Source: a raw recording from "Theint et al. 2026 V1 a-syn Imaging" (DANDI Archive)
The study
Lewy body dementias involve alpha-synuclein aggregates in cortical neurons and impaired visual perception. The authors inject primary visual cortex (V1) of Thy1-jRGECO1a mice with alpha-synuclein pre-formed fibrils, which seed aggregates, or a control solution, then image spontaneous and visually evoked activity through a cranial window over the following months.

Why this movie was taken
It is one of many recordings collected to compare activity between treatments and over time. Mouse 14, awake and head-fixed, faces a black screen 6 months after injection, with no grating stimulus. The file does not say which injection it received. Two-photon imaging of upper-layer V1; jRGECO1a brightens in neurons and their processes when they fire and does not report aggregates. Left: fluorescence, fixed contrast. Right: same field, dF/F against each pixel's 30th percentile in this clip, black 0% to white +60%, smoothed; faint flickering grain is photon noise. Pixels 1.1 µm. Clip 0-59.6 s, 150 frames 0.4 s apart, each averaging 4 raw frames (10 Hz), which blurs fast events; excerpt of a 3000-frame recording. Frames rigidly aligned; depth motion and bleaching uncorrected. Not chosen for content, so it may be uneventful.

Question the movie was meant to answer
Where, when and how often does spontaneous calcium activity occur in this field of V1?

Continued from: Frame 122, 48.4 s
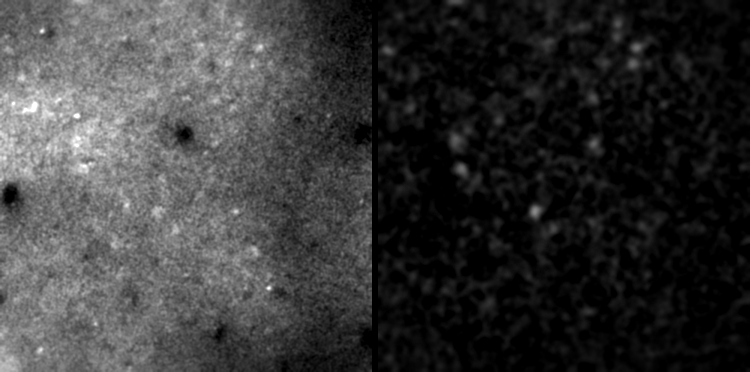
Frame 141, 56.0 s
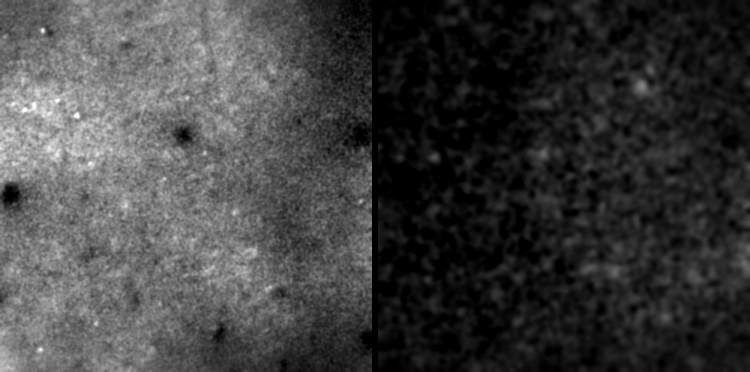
V1's shared neuropil signal reaches its deepest low and then becomes unsteady, swinging up and down every one to three seconds. The fall begins at 49.2 s and reaches about 17% below baseline at 49.6 s, when no tissue exceeds it; recovery takes until 50.8 s. A small rise at 51.2 s, with three elements brightening near the top of the brighter tissue, is cut off by a drop to 8% below at 51.6 s. The field is up again at 52.4 s by about 6%, raised at 53.6 s mainly in the lower tissue, and low from 54.0 to 54.8 s. By 56.0 s the dimmer side is raised while much of the brighter side stays low, which regional synaptic input or brain tilt could produce.

The resting specks lose only about 5% around the deepest low, a third of the neuropil's loss, and the tissue texture is unchanged, so most of this swing is probably neuropil calcium following shared input, with some contribution from blood absorption or brightness possible.

The 48.4 s element between the left-hand and central vessels lingers at 48.8 s and is gone by 49.6 s. During the 54.0-54.8 s low, one element right of the resting speck flashes at 54.4 s, one above and right of the left-hand vessel brightens and lasts until 55.6 s, at the site active at 5.2, 27.2 and 33.6 s, and one in the dimmer tissue joins. These seem driven independently of the shared input.

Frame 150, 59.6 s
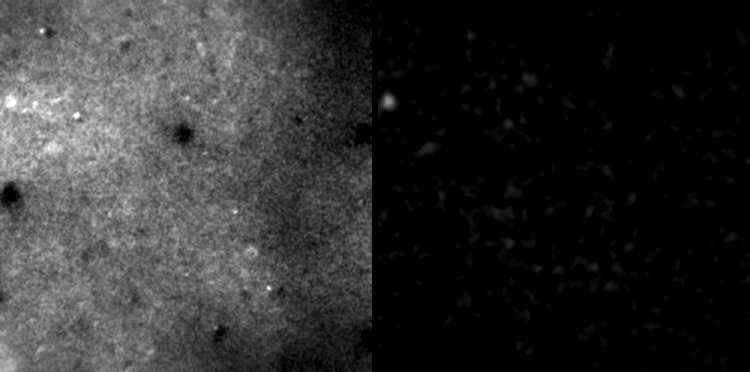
V1 ends with another run of local firing, element after element, and a shallow field-wide fall. One in the upper dimmer tissue flashes at 56.4 s. An element left of the central vessel appears at 56.8 s, peaks at 57.2 s and fades at 57.6 s, even as neuropil dF/F rises around it, and is gone by 58.4 s. Another at the lower edge is bright at 56.8 s and still visible at 57.2 and 57.6 s, weakening each step. Rise and decay at fixed places, out of step with the surroundings, make calcium entry and clearance in dendrites or bouton clusters the likely cause.

Activity then moves on. One in the upper tissue stands out at 58.0 s, and one right of the left-hand vessel is bright at 58.4 s and still raised at 59.2 s. A site near the lower edge, raised at 57.2 and 57.6 s, returns strongly at 59.2 s only. As neuropil slips to about 4% below baseline, a site above the left-hand vessel strengthens from 59.2 to 59.6 s, but the clip ends before any decay.

Overall, spontaneous activity here looks sparse in space and brief, yet frequent, with elements often returning to the same places. They fire singly for the most part, though more of them light up when the shared neuropil signal is high. That shared signal most likely reflects synaptic input common to the whole patch, but what sets its timing is not shown.

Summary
In V1, pyramidal neurons let calcium into their dendrites, spines and boutons when they spike or receive synaptic input, and jRGECO1a brightens until that calcium is pumped out. With only a black screen to see, activity should come mainly from recurrent circuits, thalamic drive and arousal.

Here most signal is unresolved neuropil, and no cell body is clearly outlined. Compact elements, probably dendrites or bouton clusters, brightened a few at a time, most for a single 0.4 s step. That is what short events should look like with a half-decay of 110-180 ms [PMC6181368]. The best-resolved transients rose and decayed at 17.6-18.4, 23.2-24.0, 26.8-27.6, 47.2-48.0 and 56.8-57.6 s; one element left of the lower vessel stayed active from 36.0 to about 40 s.

Neuropil signal also rose and fell together across the field, with peaks near 0.4, 3.6, 15.2 and 48.0 s and lows near 4.4, 16.0, 22.8, 30.0, 32.8, 36.8, 45.6, 49.6, 51.6 and 54.4 s, about 5 to 17% below the clip baseline. Resting specks dimmed less than half as much in proportion, and the tissue texture stayed the same, so most of the swing is probably neuropil calcium following shared input. Blood absorption or brightness may add to some lows, such as 4.4 and 36.8 s. A slow decline of about 6% over the clip makes later lows look slightly deeper.

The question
The movie answers much of it. Where: in scattered compact elements over most of the field, with more in brighter tissue and fewest in the dimmest, where detection is also hardest. When: throughout, during both raised and low neuropil, but nearly twice as often per frame when the neuropil was in its highest quarter. No stretch of several seconds was silent; 8.4 and 20.4 s each had clear events. How often: roughly 90 to 160 local rises in the minute, depending on the threshold, while no equally large local dips occurred, as would be expected if structures were merely moving out of focus. Their average course falls more slowly than it rises, which also favours calcium. One-step events cannot each be proved, so this is an estimate for resolvable elements, not neurons. Neither the injection nor its effect can be inferred.

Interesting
1. Field-wide lows recur irregularly, about 2-12 s apart, and some fall by about 11 points within 0.4 s. V1 neuropil fluctuates coherently over at least 200 µm in other work [PMC5519560], and blood-related changes in GFP averaged only about 1% at running onset in V1 [PMC12119086]. I am fairly confident that calcium dominates, but not of the cause, which could be arousal. Record pupil, running and a calcium-insensitive fluorophore in the same tissue.

2. Some elements fire through lows, most clearly the one left of the lower vessel at 36.0-40 s. Individual dendrites or bouton clusters may be driven by their own inputs. Confidence is moderate. Sparse labelling to trace such an element to its neuron, with fast imaging, would test this.

3. Sites repeat more than chance: about 50 returns after at least 1.2 s, against about 13 when positions are shuffled locally. Examples are left of the lower vessel (26.0 and 36.0-40 s), between the left-hand and central vessels (5.2, 27.2, 33.6 and 55.2 s) and in the dimmer tissue (11.2, 18.8, 28.8 and 34.0 s). A subset of processes may carry much of the activity. Confidence is moderate over one minute; all 3000 frames would show whether the same sites stay active.

